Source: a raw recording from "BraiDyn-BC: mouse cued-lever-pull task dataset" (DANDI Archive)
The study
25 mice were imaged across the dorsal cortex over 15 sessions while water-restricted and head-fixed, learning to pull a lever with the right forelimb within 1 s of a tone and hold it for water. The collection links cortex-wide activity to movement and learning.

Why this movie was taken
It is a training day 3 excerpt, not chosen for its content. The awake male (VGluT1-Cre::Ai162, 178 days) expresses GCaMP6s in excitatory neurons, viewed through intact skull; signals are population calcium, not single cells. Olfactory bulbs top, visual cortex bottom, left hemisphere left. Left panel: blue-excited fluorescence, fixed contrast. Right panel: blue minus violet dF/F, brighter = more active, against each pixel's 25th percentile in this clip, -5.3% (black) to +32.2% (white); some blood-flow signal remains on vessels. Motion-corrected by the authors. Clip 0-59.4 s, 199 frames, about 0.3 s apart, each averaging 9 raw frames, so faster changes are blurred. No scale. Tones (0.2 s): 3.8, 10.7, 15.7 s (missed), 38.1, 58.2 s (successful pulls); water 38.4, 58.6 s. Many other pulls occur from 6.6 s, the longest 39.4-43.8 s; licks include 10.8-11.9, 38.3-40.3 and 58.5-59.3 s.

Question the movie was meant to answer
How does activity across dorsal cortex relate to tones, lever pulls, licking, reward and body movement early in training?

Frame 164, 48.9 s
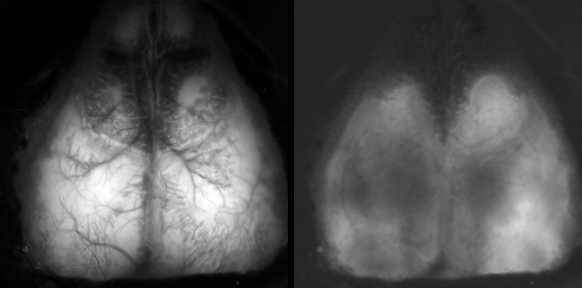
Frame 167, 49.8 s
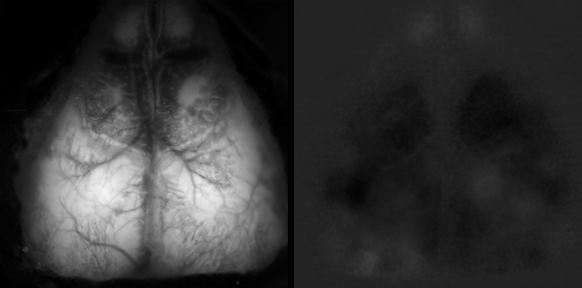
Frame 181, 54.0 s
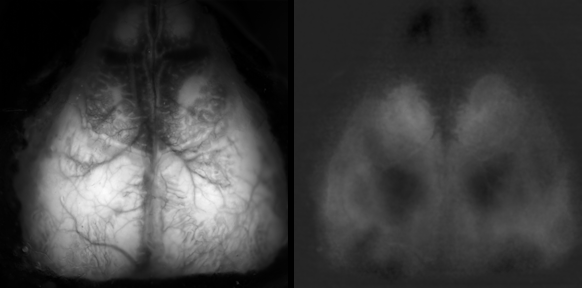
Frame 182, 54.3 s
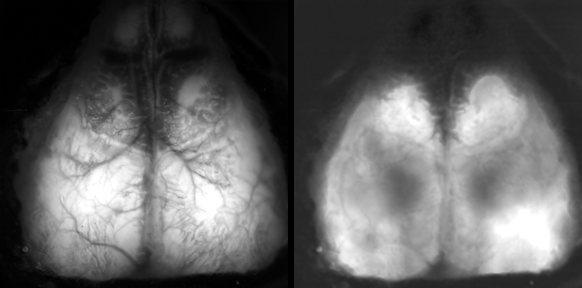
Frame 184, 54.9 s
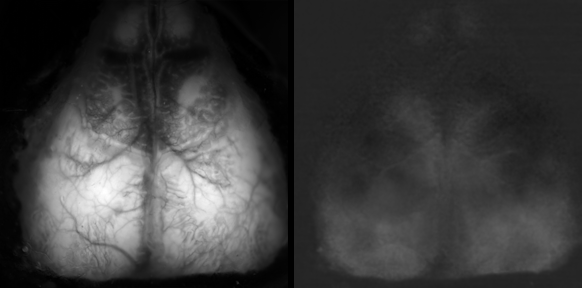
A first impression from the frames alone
The same right posterior patch lights up alone in quiet cortex and is near the core of the large bursts. Seen: a small bright focus stands out in right posterior cortex at 50.7 s, when the rest is silent and no pull is logged, and again at 57.3-57.9 s before the tone. It lies at nearly the same site as the saturated core at 54.3 s, and close to the lead at 48.3 s and the hotspots at 6.9 and 38.4 s. The notes treat the bursts and the pre-tone focus separately; the shared site suggests one local population that can be active alone (50.7 s) or recruit the wider network. Inference: it could be a visual or whisker-related association area with high excitability, an onset zone for a travelling event, or a mildly hyperexcitable focus. Against a fixed origin, frontal cortex was brighter at 54.0 s, just before the 54.3 s burst.

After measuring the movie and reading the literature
Neighbouring cortex patches flicker; no single burst source
In one mouse, brief local flashes at the back right of the cortex lie inside or next to the area that is brightest in several large bursts, but they come from at least two neighbouring regions, and four bursts with measured starts did not begin in one shared spot.

What could not be tested comes first. Burst onsets at raw frame rate, atlas position, eye and whisker movement and electrical activity were unavailable, and the sensory-stimulation movie failed to give a usable map. Cause and area identity are therefore open.

Three quiet-state patches in right posterior cortex, at 48.3, 51.0 and 57.9 s, are real: all three appear in the blue-excited image before correction. The first reader was right that the 51 s patch lies where bursts become bright. Its peak falls inside five of six burst patches at most thresholds on rise maps, two of six at the strictest, and its pixel ranks at the 91st-100th percentile of cortex in the burst frames. My earlier draft understated this. The other patches, however, also rank at the 89th-100th percentile there, since the bright zone is broad and three burst frames are clipped.

The patches are not one place. Peaks lie 21-52 pixels apart. The 48.3 s patch scarcely overlaps the other two (Dice 0-0.15), while the 51.0 and 57.9 s patches overlap by 0.11-0.65 and may be one region. Seed correlation after removing the global signal separates a lateral module from a posterior one. At least two neighbouring regions are involved. Nor is the 51 s patch alone: left lateral cortex is active with it, and by 51.3 s two stripes beside the midline are brighter.

A common source is not supported. In four of four bursts whose starts I examined, the first bright region differed: both sides at 6.6 s, right lateral at 48.3 s, frontal at 54.0 s, right posterior at 57.6-57.9 s. Frames of 0.3 s could hide a faster shared onset.

Posterior foci occur in four of four other awake movies and on both sides. In the same mouse eight days later, foci lie within 3 pixels of three of four positions, from few events; none of three unregistered mice matches as closely. Fixed functional areas would give this, but so could a local abnormality or fixed optical landmarks.

The five most prominent bursts all fall near a pull (5 of 5; p=0.005, selected afterwards), but all 14 peaks do not (p=0.14), nor do those on day 9. Against an ordinary account, this clip has four short, large right posterior transients and the other four awake clips none; the left side has four too. The dataset's authors report no aberrant events, and known drug-induced foci start from a fixed site.

The best account is known in kind: local areas flicker and are jointly recruited in bursts (abstract). What is new is only this mouse's particular positions and their recurrence.

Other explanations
1. One posterior visual module (B+C) with shifting sub-foci, active locally and recruited in bursts (about 15%; close to the first reader if its claim is limited to B/C). For: B-C r 0.89, B peak in 5 of 6 bursts, one day 9 sequence C then B and left posterior cortex. Against: A/D belongs to another module and leads one burst; at 54.0 s frontal cortex leads.
2. Single hyperexcitable focus igniting bursts (about 3-4%). For: four right posterior transients with prominence >10% and width <0.75 s here versus none in four other awake clips; B nested in bursts; recurrent positions. Against: left posterior cortex has four too; 4 of 4 examined starts differ; PMC12307678 reports no aberrant short large events (Fig. S2a,b). Widths are unreliable at 0.3 s and there is no electrical recording.
3. Vessel, baseline, averaging or display artefact (foci themselves under 3%). Subtraction is excluded by the blue panel. The 9-frame averaging can hide a fast common onset and merge foci with burst spread; white clipping hides true cores; the per-pixel 25th-percentile baseline can make patches look isolated; a 59 s excerpt gives few events.
Visual input, eye movement or left-whisker contact is a possible cause within the main account, untested.

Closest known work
Nearest opened for this recording: PMC12307678: same dataset, cortical activity synchronous with movement and task events, no aberrant events; does not analyse local quiet foci or their relation to burst cores.
PMC5604087 (opened, passages): brief >10% dF/F epileptiform events in some GCaMP6 lines; 0/7 Slc17a7-Cre;Ai95. Same amplitude range; here forms and starts vary and there is no LFP. Ai162 was not in the passages read.
PMC5550430 (opened, passages): drug-induced V1 interictal events start within a 0.32 mm cluster; here no drug and differing starts.
PMC12436497 (opened, passages): retinotopic/whisker maps in RL and area-specific ongoing activity in pups; plausible anatomy, untested here.
PMC6829116 (opened, passages): global and local coactivations coexist in human fMRI; same idea, other species and method.
PMC5328594 (abstract only): spontaneous mesoscale cortical motifs in awake and anaesthetised mice; closest kind. PMC9512619 (abstract only): fidget signals across visual areas.
Left as new: only the particular positions in this mouse and their recurrence after 8 days.

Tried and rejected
Anaesthetised sensory clip (registration r 0.94) to name areas: slow bilateral waves dominate. Spatial ICA figure unreadable through a scaling error. My first-draft statement that foci overlap bursts by at most 0.22 was withdrawn: it omitted the 48.6 s burst (0.32-0.41) and Dice penalises size differences; containment is much higher. Claim of three distinct sites narrowed to at least two regions, because B and C overlap at low threshold. Pull locking of all peaks not above chance. Transient-width test limited by 0.3 s frames. Pixel scale unknown.

